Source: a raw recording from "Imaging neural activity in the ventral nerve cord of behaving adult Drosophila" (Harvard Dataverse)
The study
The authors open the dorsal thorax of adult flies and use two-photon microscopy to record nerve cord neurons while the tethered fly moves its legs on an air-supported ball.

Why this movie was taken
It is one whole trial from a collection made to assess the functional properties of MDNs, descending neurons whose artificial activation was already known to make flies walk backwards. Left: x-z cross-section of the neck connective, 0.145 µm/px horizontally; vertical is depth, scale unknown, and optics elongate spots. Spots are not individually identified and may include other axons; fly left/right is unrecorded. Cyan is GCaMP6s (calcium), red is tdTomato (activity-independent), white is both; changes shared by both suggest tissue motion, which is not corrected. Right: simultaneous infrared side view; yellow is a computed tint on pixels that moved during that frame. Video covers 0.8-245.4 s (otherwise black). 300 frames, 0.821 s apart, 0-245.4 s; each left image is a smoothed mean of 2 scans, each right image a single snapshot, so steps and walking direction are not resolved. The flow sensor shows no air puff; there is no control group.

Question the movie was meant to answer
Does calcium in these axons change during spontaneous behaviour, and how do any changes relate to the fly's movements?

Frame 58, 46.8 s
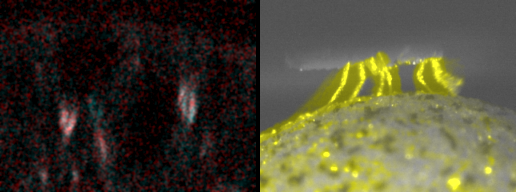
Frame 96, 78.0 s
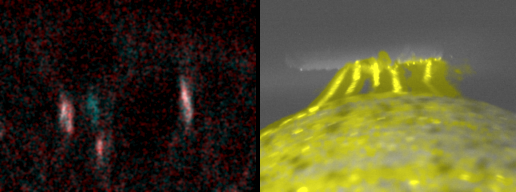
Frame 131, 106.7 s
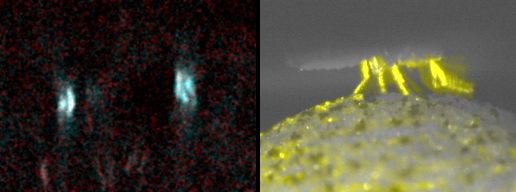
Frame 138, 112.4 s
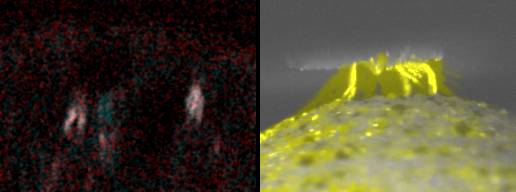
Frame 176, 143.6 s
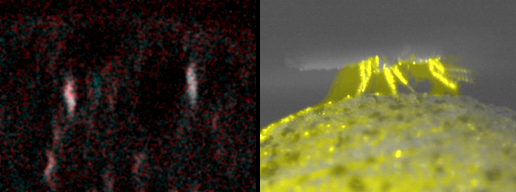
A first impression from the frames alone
Calcium builds up while the fly is visibly motionless, then the legs restart. Seen: at 90.3 and 91.1 s the legs and ball are nearly untinted, both axons are compact so motion blur is small, and GCaMP6s climbs against tdTomato, peaking at 91.9 s as the legs move again. This is the cleanest evidence here for activity separate from overt stepping and from tissue motion. Inference: a halt command, preparation of the next movement, or a response to something sensed. Because GCaMP6s lags, spiking could have begun during the last steps before the stop.

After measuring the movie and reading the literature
Backward-walking fibres can brighten while legs are still
In five of ten completely still moments in two flies, calcium in nerve fibres thought to trigger backward walking was higher at the end than just before, so the signal can be high without leg movement, but timing is too coarse to say what started it.

What cannot be settled comes first. Single scans, full-rate video and optic flow are not in these files, so I could not test when within a frame the input began or which way the fly restarted. A match of the ball pattern across the restart is at chance.

Moonwalker descending neurons make flies walk backward when artificially activated. Here the labelled axons brighten in calcium while the fly is nearly still. The ball is stationary in frames 111-112, but only 112 is entirely motionless; 111 includes a small foreleg movement. Over 110-113 the green/red ratio goes 0.49, 0.77, 1.14, 1.72. Between 111 and 112 green grows about 1.6-fold while red stays within 12%, and the axons are compact only in these frames. This is calcium, not tissue motion. The largest step, however, belongs to the restart.

A burst confined to the time before the ball stopped predicts flattening increments, which is not what is seen. One burst with the foreleg movement in 111 and another at restart was not tested and remains possible. The second fly has two similar pauses, 0.34 to 0.99 and 0.61 to 1.08, but most of the climb there is into the first still frame. What follows is closer to a plateau, adding 0.03-0.10. A plateau needs continuing input for a fast-decaying indicator, so I favour input during stillness, at about even odds.

Counted over four movies from two flies, the ratio ended above the preceding frame in both axons in 5 of 10 strictly still runs, and fell in 1, with another close. None of the five is in the first fly's other trial. Rises are no commoner in quiet frames than in moving ones, and over all 40 pauses with a still ball it clearly rises in 3 and falls in 24. This is not a general stop signal.

Most falling pauses are foreleg rubbing. Standing frames keep their calcium better than rubbing frames (p=0.004), but the contrast was found after looking, is not significant in fly 2 alone (p=0.16), and depends largely on one trial (p=0.15 without it). It is a lead.

The source paper reports MDN events before backward walking and says the indicator is too slow to establish precedence. Activity before movement is also known for descending populations. What is left is a few examples with still legs. Halt command, preparation, sensory response and unseen pushing remain undistinguished, as does whether every axon is an MDN.

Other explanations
1. Indicator lag after the final foreleg movement in 111, plus a second burst at restart: about 0.3. For: the jump comes into the first still frame here and in both fly-3 cases. Against: deconvolved drive in 112 and the fly-3 plateaus, which need some further input or slow kinetics.
2. Video/imaging offset of up to one frame: about 0.1. Against: axons are compact in exactly 111-112. The movie-wide width-ball correlation peaks at zero lag but is only 0.16, a weak sync test.
3. Tissue motion, focus or display: below 0.05 (red nearly flat). Left/right ratio correlation 0.96, red 0.28.
4. Unseen effort (pushing on the ball, head, proboscis): about 0.3, overlapping with the best explanation. dMANs, whose driver shares VT50660-AD, mark six-leg pushdown in the paper; contaminating axons cannot be excluded.
5. Chance meeting of a spontaneous event and a pause: about 0.3, also overlapping. Big rises are not enriched near stops (circular shift p=0.83 here; 0.34, 0.95, 0.80 elsewhere), against a general halt signal.

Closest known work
PMC6197219 (opened) is nearest: same data, indicator and axons; events precede anterior ball rotation on average. Left as new: individual still-leg examples, not sorted out in the passages read.
PMC9605690 (opened): DN populations; few encode rest, population activity diverges just before walking; MDNs not identified, backward walking not analysed.
PMC10076225 (opened): MANs encode pushing and backward walking; ascending cells.
PMC6097840 (opened): larval MDNs halt forward crawling through Pair1 and drive backward crawling.
PMC13001486 (opened): synchronous MDN firing needed to initiate backward walking; stimulated.
PMC7710706 (opened): MDN activation switches rest or forward walking to backward walking; no spontaneous MDN recording in passages read.
PMC11446846 (opened): halt neurons are other cell types; MDN used as backward-walk driver.

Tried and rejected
General stop signal: rejected (fall in 24 of 40 pauses, clear rise in 3; no enrichment).
Standing against foreleg rubbing: quiet frames +0.037 (n=25), rubbing -0.110 (n=100); segments permuted within movie p=0.004. It holds for seven threshold sets (p 0.0005-0.02) and for dropping any one movie except fly3_1628. In fly2_1439 there is no frame-level difference (-0.021 against -0.030) and inferred drive is slightly higher in rubbing (1.02 against 0.96). Mean ratio level is similar in both states in the main movie (z 0.88 and 0.80). 'Quiet' was defined by forelegs, so three of 13 runs contain hindleg tint. Post hoc; downgraded.
Ball direction and ratio: anterior shifts go with a higher ratio only weakly (pooled p=0.053), 1-5% false accepts; not used.
Duplicate frames: none (minimum difference above 9).
Processing: each image is a mean of two scans, and the fitted curve depends on that. Averaging within a frame cannot draw signal from the next frame. Blur between frames is unlikely, as split axons in 110 and 113 leave no ghosts in 111-112 (inference). The sync allowance of one frame remains.

